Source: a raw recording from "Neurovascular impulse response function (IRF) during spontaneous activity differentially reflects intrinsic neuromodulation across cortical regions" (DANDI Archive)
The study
The authors use widefield imaging of dorsal cortex in awake, head-fixed mice to ask how spontaneous neuronal activity relates to blood signals and to release of norepinephrine or acetylcholine.

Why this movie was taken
It is one of many resting-state recordings, not chosen for its content; no stimulus was given. The female Thy1-jRGECO1a mouse has EEG electrodes and windows over both hemispheres, anterior up (possibly rotated or mirrored). Left: population neuronal calcium (jRGECO1a). Middle: norepinephrine (GRAB-NE). Right: total haemoglobin from reflectance (blood volume). All show the same field; brighter is above and darker below each pixel's clip median, so steady levels are invisible. Outside the exposed cortex is black. Single cells are not resolved. Fluorescence was corrected for haemoglobin absorption, but vessel artefacts can remain; motion and bleaching were not corrected. Clip 0-54 s, 181 frames, 0.3 s apart; in the middle and right panels every other frame is interpolated. Spatial scale not recorded. Pupil was about 55% of eye diameter until 8 s, 33-35% at about 20-36 s, then about 40% from 40 s; whisking was highest near 6-10 and 36-42 s.

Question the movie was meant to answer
How do calcium, norepinephrine and blood volume vary over time and across cortex, and does their relation change with arousal?

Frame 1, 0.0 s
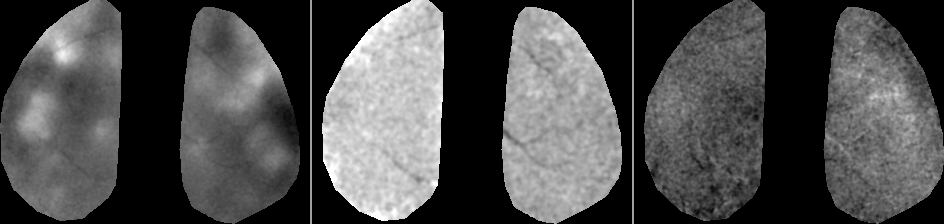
The dorsal cortex of an awake mouse is running on its own here, with no stimulus. Its pyramidal neurons carry jRGECO1a, so the calcium signal pools the spiking and synaptic drive of many excitatory cells. Locus coeruleus axons branch through the whole sheet and release norepinephrine, which GRAB-NE reports. Pial and penetrating vessels set total haemoglobin: in other work, local activity dilates arterioles within about a second or two, while norepinephrine can constrict them through adrenergic receptors on vascular muscle. The recording asks how these two influences combine as arousal changes.

At this moment the mouse is aroused, its pupil about 55% of eye diameter. Norepinephrine is above its clip median almost everywhere in both hemispheres, as expected of a diffuse projection, although uncorrected bleaching could inflate this early level. Calcium is instead patchy: separate groups of neurons are active at an anterior-lateral focus and a broader lateral patch, probably sensorimotor, with roughly matching patches in the other hemisphere, as callosally linked areas often show. Blood volume is mostly low in one hemisphere and somewhat higher laterally in the other, without copying the calcium foci. That would fit noradrenergic constriction plus a delayed vascular response, but one frame cannot establish either.

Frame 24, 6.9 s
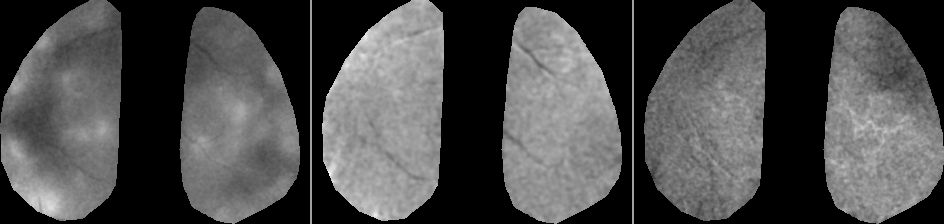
Cortical activity moves between areas in brief bursts while norepinephrine and blood volume swing in opposite directions. Anterolateral neurons fire in both hemispheres at 1.2-2.4 s, and by 3.0 s blood has risen anterolaterally, mainly in one hemisphere. By 3.6 s a large lateral-posterior population there, probably sensory, is strongly active without a matching burst opposite, so callosal pairing is loose. Calcium subsides by 4.2 s, when blood volume peaks over that burst about 0.6 s after it. This lag suits arteriole dilation, though blood also rises more weakly on the other side.

From 5.4 s GRAB-NE brightens across both hemispheres, peaking at 6.0 s as blood volume reaches a low, just before the strongest whisking. A locus coeruleus burst constricting vessels could explain this, but the two change together at the 0.6 s sampling. Large vessels also brighten in GRAB-NE, so motion or imperfect haemoglobin correction adds to it there. Absorption alone is a less likely cause of the tissue swing: in one control mouse whose sensor cannot bind norepinephrine, fluorescence was only weakly tied to blood (r about -0.2). By 6.9 s blood partly recovers, least anterolaterally, where calcium had also fallen. Bleaching cannot explain the early high GRAB-NE level, since it fell within 1.2 s and rebounded.

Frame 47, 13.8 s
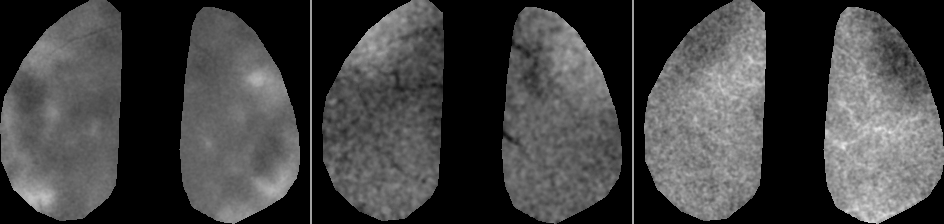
As arousal begins to fall, the cortex goes through two more noradrenergic surges and then loses much of that drive as its vessels refill. Central neurons fire at 6.0-6.9 s, and by 7.2 s blood pools around branching central vessels on both sides, about a second later, as neurovascular dilation predicts. During strong whisking GRAB-NE then surges across both hemispheres, peaking at 8.4 s and strongest anteriorly and laterally, while blood falls widely to a low. A large lateral population, probably sensorimotor, fires mainly in one hemisphere at 8.1 s. Bright vessels in GRAB-NE mean motion or residual haemoglobin signal contributes to part of this.

Norepinephrine eases by 9.6 s, then rises again on both sides from 10.8 to 12.0 s, with blood lowest at 11.4 s. That drop extends over medial cortex where calcium is not low, which fits a diffuse constrictor better than local neuronal silence. By 13.8 s GRAB-NE has fallen over most cortex and blood has risen, starting anteromedially at 12.6 s, mainly in one hemisphere. Calcium is quieter, so vessels may refill because constriction lifts, plus delayed dilation from earlier bursts. Anterolateral cortex lags, keeping higher GRAB-NE and less blood.

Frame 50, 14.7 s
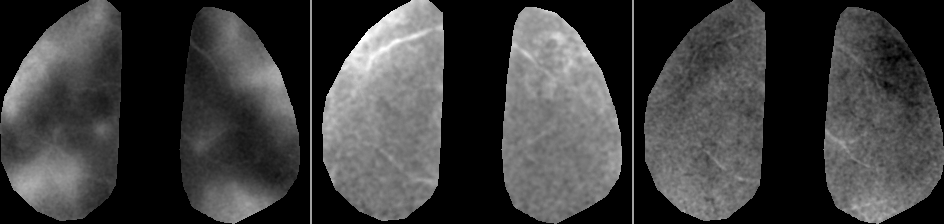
Noradrenergic tone rebounds within a second, so the fall at 13.8 s was a brief trough rather than a settled loss of drive. GRAB-NE rises across both hemispheres, most strongly anterolaterally, while blood volume falls widely. A locus coeruleus burst reaching the whole sheet would fit, but both signals change almost together, faster than constriction would be expected to follow release. Alternate-frame interpolation hides their exact order. The anterior vessel flips from dark to bright in GRAB-NE, so motion or residual haemoglobin signal probably contributes along large vessels.

Neurons reorganise more selectively. Anterolateral populations fire in both hemispheres at 14.4 s while medial and central cortex falls quiet; by 14.7 s posterior populations join on both sides. This looks like coordinated bilateral recruitment, possibly callosal or through shared thalamic input. Blood volume is lowest near the active anterolateral cortex, but dilation from this burst would not yet be due.

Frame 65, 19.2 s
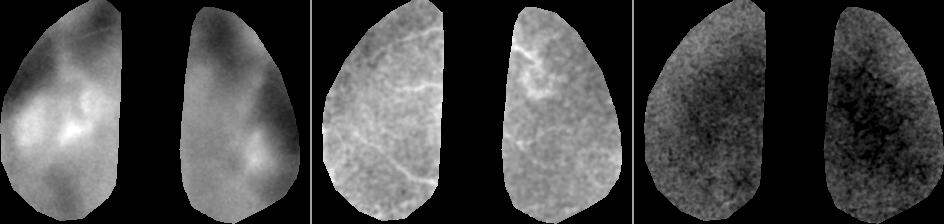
The cortex completes another fill-and-empty cycle of its vessels. GRAB-NE stays high through 16.2 s while blood volume reaches a low at 15.6 s, deepest anteriorly in one hemisphere. Norepinephrine then eases and blood refills from posterior and lateral cortex, becoming high across both hemispheres by about 17.7 s. Refilling is strong near the lateral neurons that fired at 15.6 s, as delayed dilation would predict, but its bilateral spread suggests a shared release from constriction too.

Blood then drops almost everywhere: by 18.6 s it has made about three-quarters of its fall to the 19.2 s low, while GRAB-NE is still near its median and rises clearly only at 19.2 s. A GRAB-NE rise therefore does not visibly lead this emptying. Branching vessels, probably arterial, lose blood together with the tissue around them and simply swing further, so the order does not show constriction starting upstream. Lows near 11.4, 15.6 and 19.2 s suggest a roughly 4 s rhythm, possibly vasomotion, continuing as the pupil narrows.

Neurons switch faster: anterolateral populations burst on both sides at 18.0 s, more strongly in one, then lateral activity gives way to broad central recruitment by 19.2 s, before dilation from it would be due.

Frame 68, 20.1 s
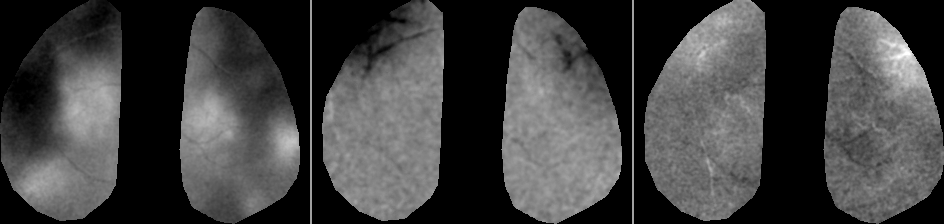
Vessels begin refilling regionally as the narrowed pupil marks lower arousal. Blood volume climbs first in anterolateral cortex on both sides, where branching vessels, probably pial arteries, brighten by 19.8 s. Central cortex follows by 20.1 s, with fine vessels there and posteriorly standing out because they swing further than the tissue. Anterolateral cortex lagged at 13.8 s, so refilling has no fixed route.

Anterolateral neurons are active at 19.8 s, too late to have started this rise, but they had also fired on both sides at 18.0 and 18.9 s, about a second before blood began to climb there, so neurovascular dilation fits. The central burst at 19.2 s may likewise contribute: central blood recovers sooner in the hemisphere that fired more. GRAB-NE falls mainly anterolaterally, consistent with local release from constriction, but its darkest structures are vessels, so haemoglobin absorption or motion may explain part of it.

Neurons swing faster: posterior cortex of one hemisphere falls nearly silent at 19.8 s and recovers by 20.1 s, while paired central populations become active. Such brief on-off alternation resembles the slow, synchronised activity known from quiet wakefulness.

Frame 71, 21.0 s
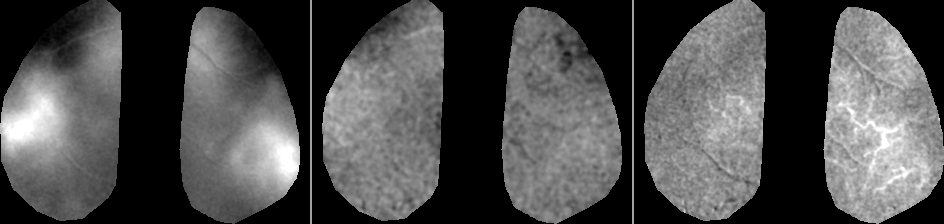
Lateral cortex rebounds from near-silence to strong firing on both sides, while arterial filling moves backward, most strongly in one hemisphere. By 20.4 s the central population falls quiet in one hemisphere and weakens in the other as lateral foci ignite; these grow into broad patches by 20.7 s, and their peaks shift posterolaterally by 21.0 s. Synchronous recovery from a brief silent state, spreading through local or thalamocortical connections, could produce this, probably in sensory cortex.

A branching vessel tree, probably pial arterioles, fills through central and posterior cortex of one hemisphere. The tissue beside it fills in step but about two-thirds as far, so upstream dilation is possible without the order showing it. Central firing at 19.2-20.1 s may contribute, but it was stronger overall in the other hemisphere, whose central cortex gains only about half as much blood. Local calcium alone therefore does not set the size of the response.

GRAB-NE barely changes around the filling tree and shows no clear dark copy of it, so neither a local norepinephrine fall nor haemoglobin leakage readily explains this dilation. Anterolaterally GRAB-NE recovers as blood recedes, keeping the opposition there.

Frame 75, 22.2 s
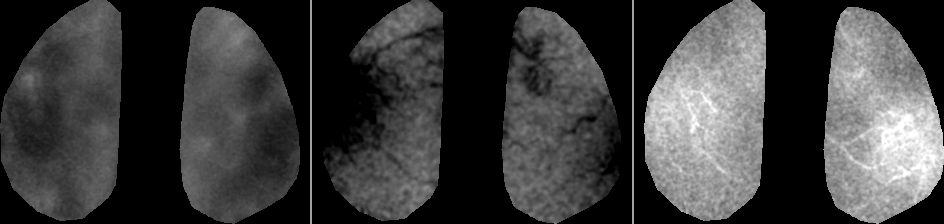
Lateral cortex ends its burst abruptly, and blood then builds up around the neurons that fired. Firing peaks on both sides at 21.3 s, retreats to the lateral margins at 21.6 s while more posteromedial populations join, then collapses by 21.9 s. By 22.2 s calcium is lowest where the burst was strongest, consistent with a synchronised down state.

In the hemisphere that filled first, blood spreads from the branching vessels into posterolateral tissue, matching the calcium patch. The other hemisphere's vessels and lateral tissue now fill steeply too, so the weaker response I noted was partly a delay. Neurovascular dilation fits, with earlier activity contributing.

GRAB-NE stays nearly level until 21.6 s, so a norepinephrine fall probably did not start this filling. It then drops across both hemispheres, most steeply over the lateral burst zone of the later-filling side, which is also where blood rises most in this step. Haemoglobin absorption could therefore contribute, as the dark vessels suggest. It cannot be the whole cause, because posterolateral blood had already risen strongly on the first side by 21.6 s without a GRAB-NE dip. Activity-linked acidification dimming the sensor or local norepinephrine loss remain possible.

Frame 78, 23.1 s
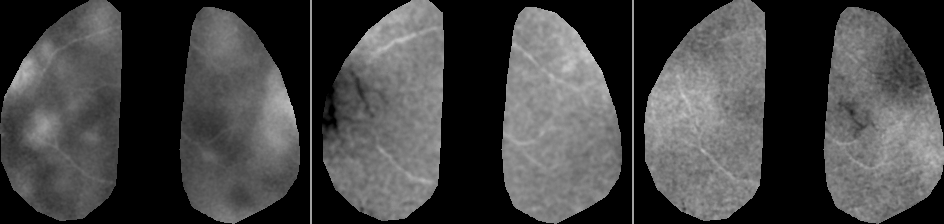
The cortex begins emptying its vessels while tissue GRAB-NE recovers. The lateral blood pool of the hemisphere that filled first drains fastest, losing nearly half its excess by 22.8 s, and its distal arterial branches fade. By 23.1 s a central branching vessel there is darker than the tissue around it, which fits local arteriolar constriction, although vessels swing further than tissue throughout. The fall, about 4 s after the 19.2 s low, keeps a slow rhythm plausible.

GRAB-NE rises widely, so noradrenergic constriction could contribute, and it recovers most where blood drains fastest. The lateral dip in the later-filling hemisphere persists along vessels roughly matching its blood-filled tree, so residual haemoglobin absorption may explain part of that dip. Vessels that brighten in all three signals by 22.8 s instead suggest motion or overcorrection.

Neurons leave their quiet state by 22.5 s: an anteromedial-to-lateral band fires in one hemisphere, a lateral focus in the other. Activity then shifts, reaching both lateral margins by 23.1 s. Blood falls despite this renewed firing, whose dilation would hardly be due yet.

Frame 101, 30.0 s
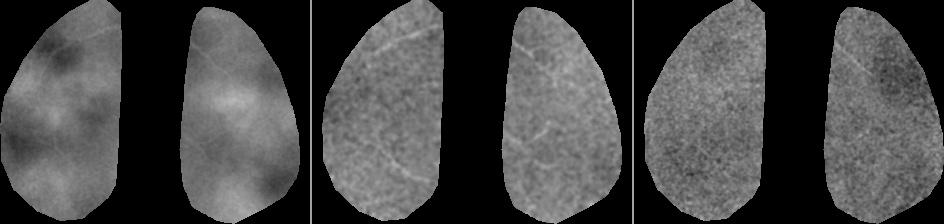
As arousal stays low, the cortex passes through a near-global silence and then renewed bilateral bursts. Lateral neurons fire strongly in one hemisphere at 23.4 s, then shut off by 24.3 s while central populations still fire, and by 25.5 s only small foci remain. Anterolateral neurons reignite symmetrically at 26.4 s, and at 27.6-27.9 s broad lateral populations fire strongly on both sides, a down-to-up transition probably coordinated by callosal or thalamic input.

Blood volume falls to a low at 24.0 s while GRAB-NE is moderately high, so constriction may be opposing dilation from the earlier firing. It refills by 25.2 s, most in one anterolateral area where neurons fire modestly at 24.9-25.2 s. GRAB-NE then drops steeply by 27.6 s, with the burst, while hemisphere-wide blood has barely changed. Absorption therefore does not readily explain that drop; motion, visible as paired dark and bright vessel edges, sensor acidification or norepinephrine loss could. Blood rises to a moderate peak at 29.4 s, about 1.5-2 s after the burst, when GRAB-NE is also lowest, so delayed dilation and lifted constriction could combine.

Lateral neurons fire again at 29.7 s. By 30.0 s GRAB-NE recovers and blood recedes. The irregular lows weaken my 4 s rhythm.

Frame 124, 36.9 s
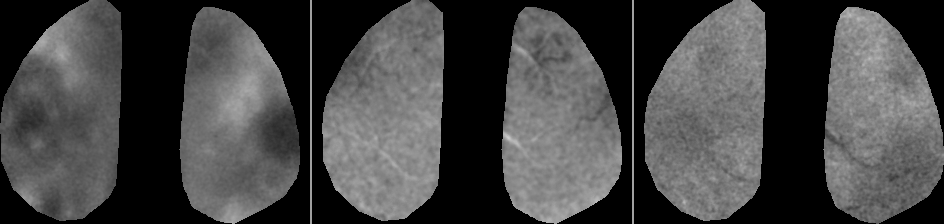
At low arousal, blood keeps following local bursts by about a second, while opposition to GRAB-NE also persists. Central neurons fire on both sides at 30.3 s, then anterolateral to lateral neurons fire in one hemisphere at 30.6 s; a blood pool forms around branching vessels on that side only at 31.2 s, while GRAB-NE there is not low. Neurons then fall widely quiet before anterolateral cortex fires on both sides at 32.4 s, bordering deeply silent cortex behind it, and blood accumulates anterolaterally by 33.0-33.6 s. Lateral populations burst strongly on both sides at 33.9 s, and lateral and posterior blood rises by 34.8 s, most in one hemisphere. This fits neurovascular dilation trailing shifting up states.

GRAB-NE darkens anteriorly at 33.0-33.6 s over the filling tissue, then falls across both hemispheres to a trough at 35.4 s while blood is raised. Haemoglobin absorption, sensor acidification or norepinephrine loss could contribute; vessels dark in both signals at 33.6 s suggest motion.

After anterolateral bursts at 35.1 and 35.7 s and a central burst at 36.3 s, the alternation softens by 36.9 s as whisking resumes, perhaps early arousal. GRAB-NE recovers to its median. Blood is higher anterolaterally and laterally in the hemisphere whose lateral neurons had kept firing.

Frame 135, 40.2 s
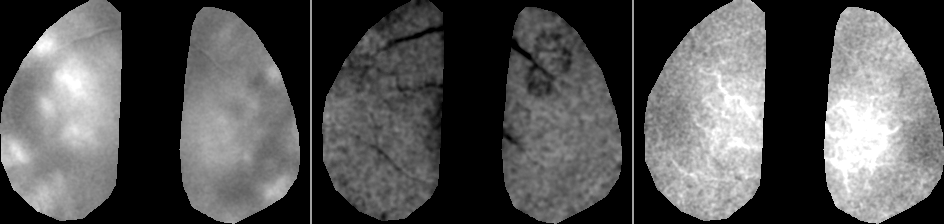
The cortex drops into deep silence, then recovers into a large bilateral burst that its vessels follow closely. Anterolateral neurons fire on both sides at 37.5 s and retreat to the lateral margins. By 38.4 s most of one hemisphere is nearly silent and the other is much quieter, so the softening I read as early arousal was not sustained. Paired central populations ignite almost equally at 39.3 s and hold through 39.9 s; by 40.2 s the burst spreads and becomes stronger in one hemisphere, resembling a down-to-up transition despite strong whisking.

Blood stays low through 39.0 s despite the anterolateral burst, while GRAB-NE is steady or slightly high, so noradrenergic tone may have opposed dilation. By 40.2 s blood floods central cortex along branching vessels, probably arterioles, about a second after ignition. The pool is slightly larger where firing is now weaker, but the earlier central burst was nearly equal on the two sides.

GRAB-NE darkens anteriorly by 39.6 s, away from the central burst but where blood rises, then falls across both hemispheres. Released constriction could therefore amplify neurovascular dilation, although strongly dark vessels implicate haemoglobin absorption or motion.

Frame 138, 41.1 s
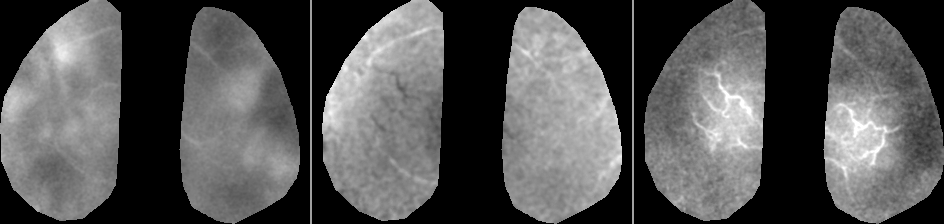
Norepinephrine rebounds across both hemispheres as the pupil widens slightly and whisking continues, while blood stays concentrated over central cortex. The burst is sustained: at 40.5-40.8 s calcium is high over almost all of both hemispheres, stronger in one, with an intense anterolateral focus there at 40.8 s, and it only begins to wane at 41.1 s. Such a long, widespread active state contrasts with the brief alternation before it and fits rising arousal.

Blood recedes first from anterior and lateral cortex as GRAB-NE rises, but the central pools persist around branching, probably arterial, vessels. Diffuse noradrenergic constriction competing with local activity-driven dilation would produce this pattern.

GRAB-NE recovers least over central cortex of the stronger-firing hemisphere, where dark branches partly match the blood-filled tree, implicating residual haemoglobin absorption there. The anterior vessel flips from dark to bright, so motion or overcorrection may also exaggerate the rebound.

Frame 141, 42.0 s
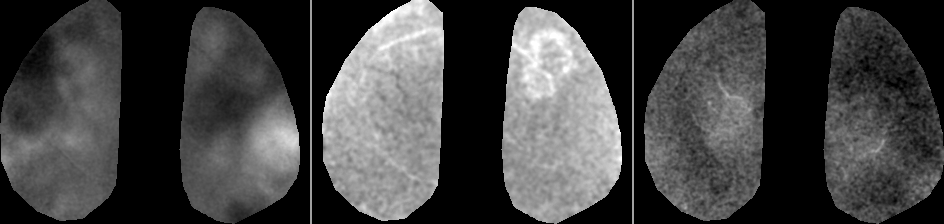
Diffuse noradrenergic tone now coincides with the emptying of the central vessels. GRAB-NE peaks at 41.4 s, most strongly in anterior and lateral cortex of both hemispheres, then eases there, leaving every region raised at 42.0 s but anterior cortex still highest. Blood falls widely, and only short trunks of the branching trees remain, which fits constriction plus the end of activity-driven dilation. Central cortex, where GRAB-NE is least raised, keeps its blood longest. The trees empty sooner in the weaker-firing hemisphere; on both sides their branches keep more blood than the tissue beside them, as expected if vessels simply swing further. GRAB-NE's dark central branches fade along with the blood, and bright anterior vessel loops appear, so residual haemoglobin signal or motion still inflates this opposition.

The long active state ends as well. Lateral populations fire in both hemispheres at 41.4 s, intensely in one, and calcium drops widely by 41.7 s. By 42.0 s only the other side's lateral population is active, opposite deep anterolateral silence. Whisker input could contribute; dilation from these bursts is not yet due.

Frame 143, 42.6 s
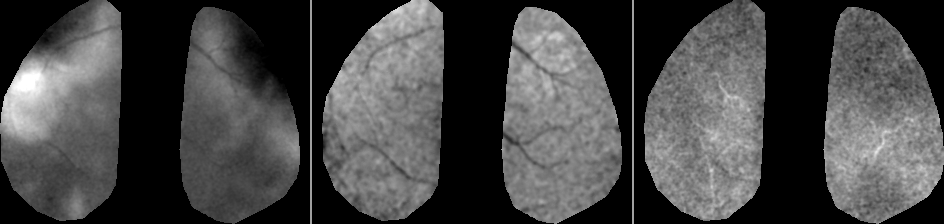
The cortex begins refilling its vessels as noradrenergic tone eases, while anterolateral neurons drop into a deep bilateral silence and one side fires out of it. By 42.3 s the lateral burst has ended and calcium collapses along both anterolateral margins. At 42.6 s an intense lateral focus ignites in the opposite hemisphere, with a band reaching anteromedially, while the first hemisphere's anterolateral margin stays quiet. A down-to-up transition, perhaps triggered by thalamic or whisker input, could do this.

Blood rises around central and posterior branches on both sides, probably arterioles, and in posterolateral tissue near the 41.4 and 42.0 s bursts. Neurovascular dilation fits, with the new focus too recent to contribute. GRAB-NE falls moderately across both hemispheres, so released constriction may help.

The vessels now dark in GRAB-NE mostly differ from the filling tree, and some are also dark in calcium, so motion or overcorrection, rather than that tree's blood gain, probably darkens them.

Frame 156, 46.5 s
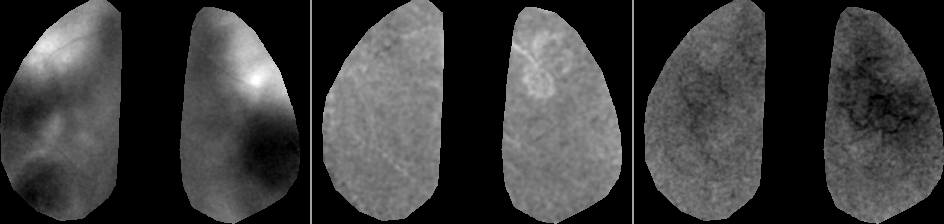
The cortex completes another fill-and-empty cycle, and its emptying is lopsided. GRAB-NE falls over both hemispheres by 43.2 s, just after the strongest whisking ends, and stays low, mainly anteriorly, through 44.4 s. Blood meanwhile spreads from the branching vessels into nearly all tissue, as expected if constriction lifts while the recent lateral bursts drive dilation.

GRAB-NE then recovers sooner and further in one hemisphere, and that is the side whose blood drains first, starting in lateral cortex where neurons were most deeply silent at 43.8 s. Stronger noradrenergic constriction and withdrawn activity-driven dilation could both contribute there, and so could a shared optical error. By 45.9 s that hemisphere's branching vessels, probably arterioles, are darker than its tissue. The anterior vessel's dark-to-bright flip in GRAB-NE still implicates motion or haemoglobin.

Neurons reignite as paired anterolateral and lateral foci at 45.3 s; by 46.5 s firing concentrates anterolaterally, with posterolateral cortex silent in one hemisphere and partly so in the other. Blood has not yet answered these bursts, perhaps because constriction outweighs dilation.

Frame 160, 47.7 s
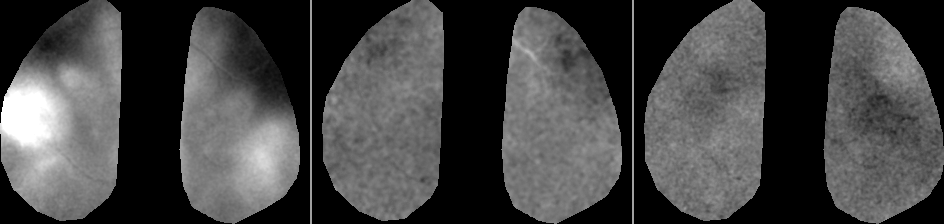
Blood now fills anterolateral cortex where neurons have just fired, while central cortex stays comparatively empty. Blood rises there from 46.8 s and peaks around 47.4 s, clearly in one hemisphere and weakly in the other, about a second after the paired anterolateral burst. So my suggestion that constriction was outweighing dilation was premature: at least part of the missing response was neurovascular delay.

GRAB-NE darkens over the same anterolateral areas on both sides by 47.4 s, with much smaller change elsewhere. Such local dips suggest activity-linked acidification of the sensor, haemoglobin absorption or local norepinephrine loss rather than a uniform fall in noradrenergic tone. The clear dip despite weak filling in one hemisphere argues against absorption alone.

Neurons cycle faster: one lateral population fires intensely at 47.1 s, falls nearly silent with most of its hemisphere at 47.4 s, then reignites more broadly at 47.7 s, resembling delta-range up-down alternation. Opposite posterolateral neurons activate during that silence, so the hemispheres are only loosely coupled.

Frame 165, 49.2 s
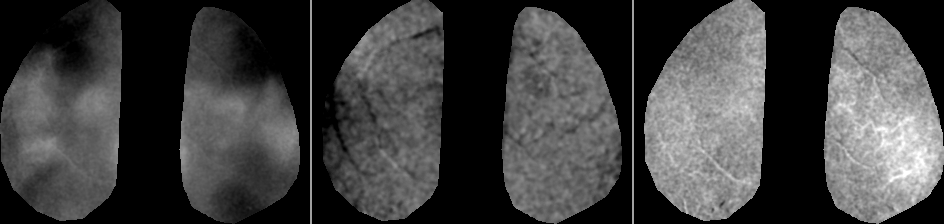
Blood floods lateral and posterior cortex after its neurons fire, and repeated bursts fill more than one intense burst. The lateral population that reignited at 47.7 s collapses to a small focus by 48.0 s, and blood is raised there by 48.6 s, when it becomes broadly high in both hemispheres. In the opposite hemisphere lateral and posterolateral neurons fire at 47.7 s and then again and again from 48.3 to 48.9 s; there branching vessels, probably arterioles, and posterolateral tissue fill most by 49.2 s. Neurovascular dilation fits both lags, with the larger pool following the more sustained firing rather than the brightest burst.

GRAB-NE instead dips deepest over the single intense burst zone at 48.6 s, with only a shallow dip where blood pools most. That argues against simple absorption and leaves activity-linked acidification or local norepinephrine loss, although dark vessels in the dip implicate residual haemoglobin or motion. A milder general fall by 49.2 s could also lift constriction.

Neurons meanwhile alternate quickly: paired anterolateral foci ignite at 48.3 s, lateral margins fire intensely at 48.9 s, then anterior cortex falls silent on both sides.

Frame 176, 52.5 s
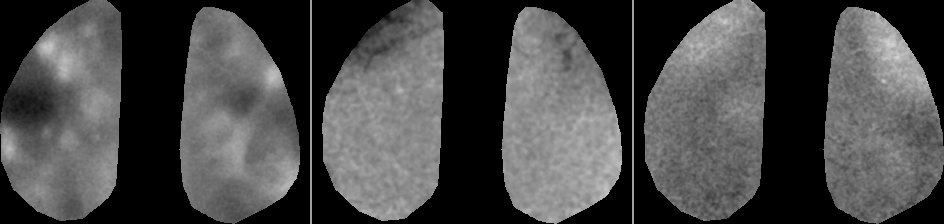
Anterolateral neurons burst repeatedly on both sides, and blood then moves forward to meet them. Posterolateral neurons of one hemisphere fire once more at 49.5 s; their blood pool peaks at 49.8 s and drains steadily after that, while lateral firing collapses by 50.4 s. Paired anterolateral populations fire from 50.7 to 51.3 s, by then with most cortex behind them silent, pause at 51.6 s, fire again at 51.9 s and fall quiet at 52.2 s, leaving smaller central and posterolateral foci. Blood rises anterolaterally in one hemisphere by 51.6 s and more weakly in the other by 52.5 s, roughly one to two seconds after the first burst, again supporting neurovascular dilation.

GRAB-NE climbs over central and posterior cortex as blood empties there by 52.2 s, consistent with diffuse noradrenergic constriction, yet stays low anterolaterally. That dip is larger where blood rises less, so absorption alone is unlikely; sensor acidification or local norepinephrine loss could contribute. Dark branches matching the earlier blood pool at 49.8-50.4 s show that some residual absorption or motion remains along vessels.

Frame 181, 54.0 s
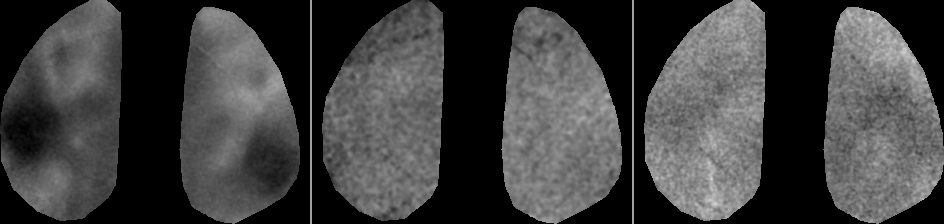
Blood filling moves from anterolateral into central and posterior cortex as GRAB-NE evens out between regions. The anterior pool that followed the earlier bursts fades only slowly after 52.8 s. Meanwhile a central-to-posterolateral band fills in one hemisphere by 53.4 s and largely drains by 54.0 s. In the other, a posterior branch, probably an arteriole, stands out as the tissue fills by 54.0 s; its greater swing may explain why it is seen first.

Lateral and posterolateral firing at 52.5-52.8 s could have driven part of this, but the medial branch follows little strong local activity. GRAB-NE falls over central and posterior cortex, most in one hemisphere, so lifted constriction may help. It evens out there because the rest of the cortex falls to meet the anterolateral dip, which is still present at 54.0 s. The persistent dark vessel in that dip implicates motion or haemoglobin.

Neurons fire as paired lateral foci at 53.1 s, then anterolaterally while central and lateral cortex falls deeply silent at 53.7 s. By 54.0 s central populations recover, leaving paired lateral silence. The clip ends before blood could fully answer this burst.

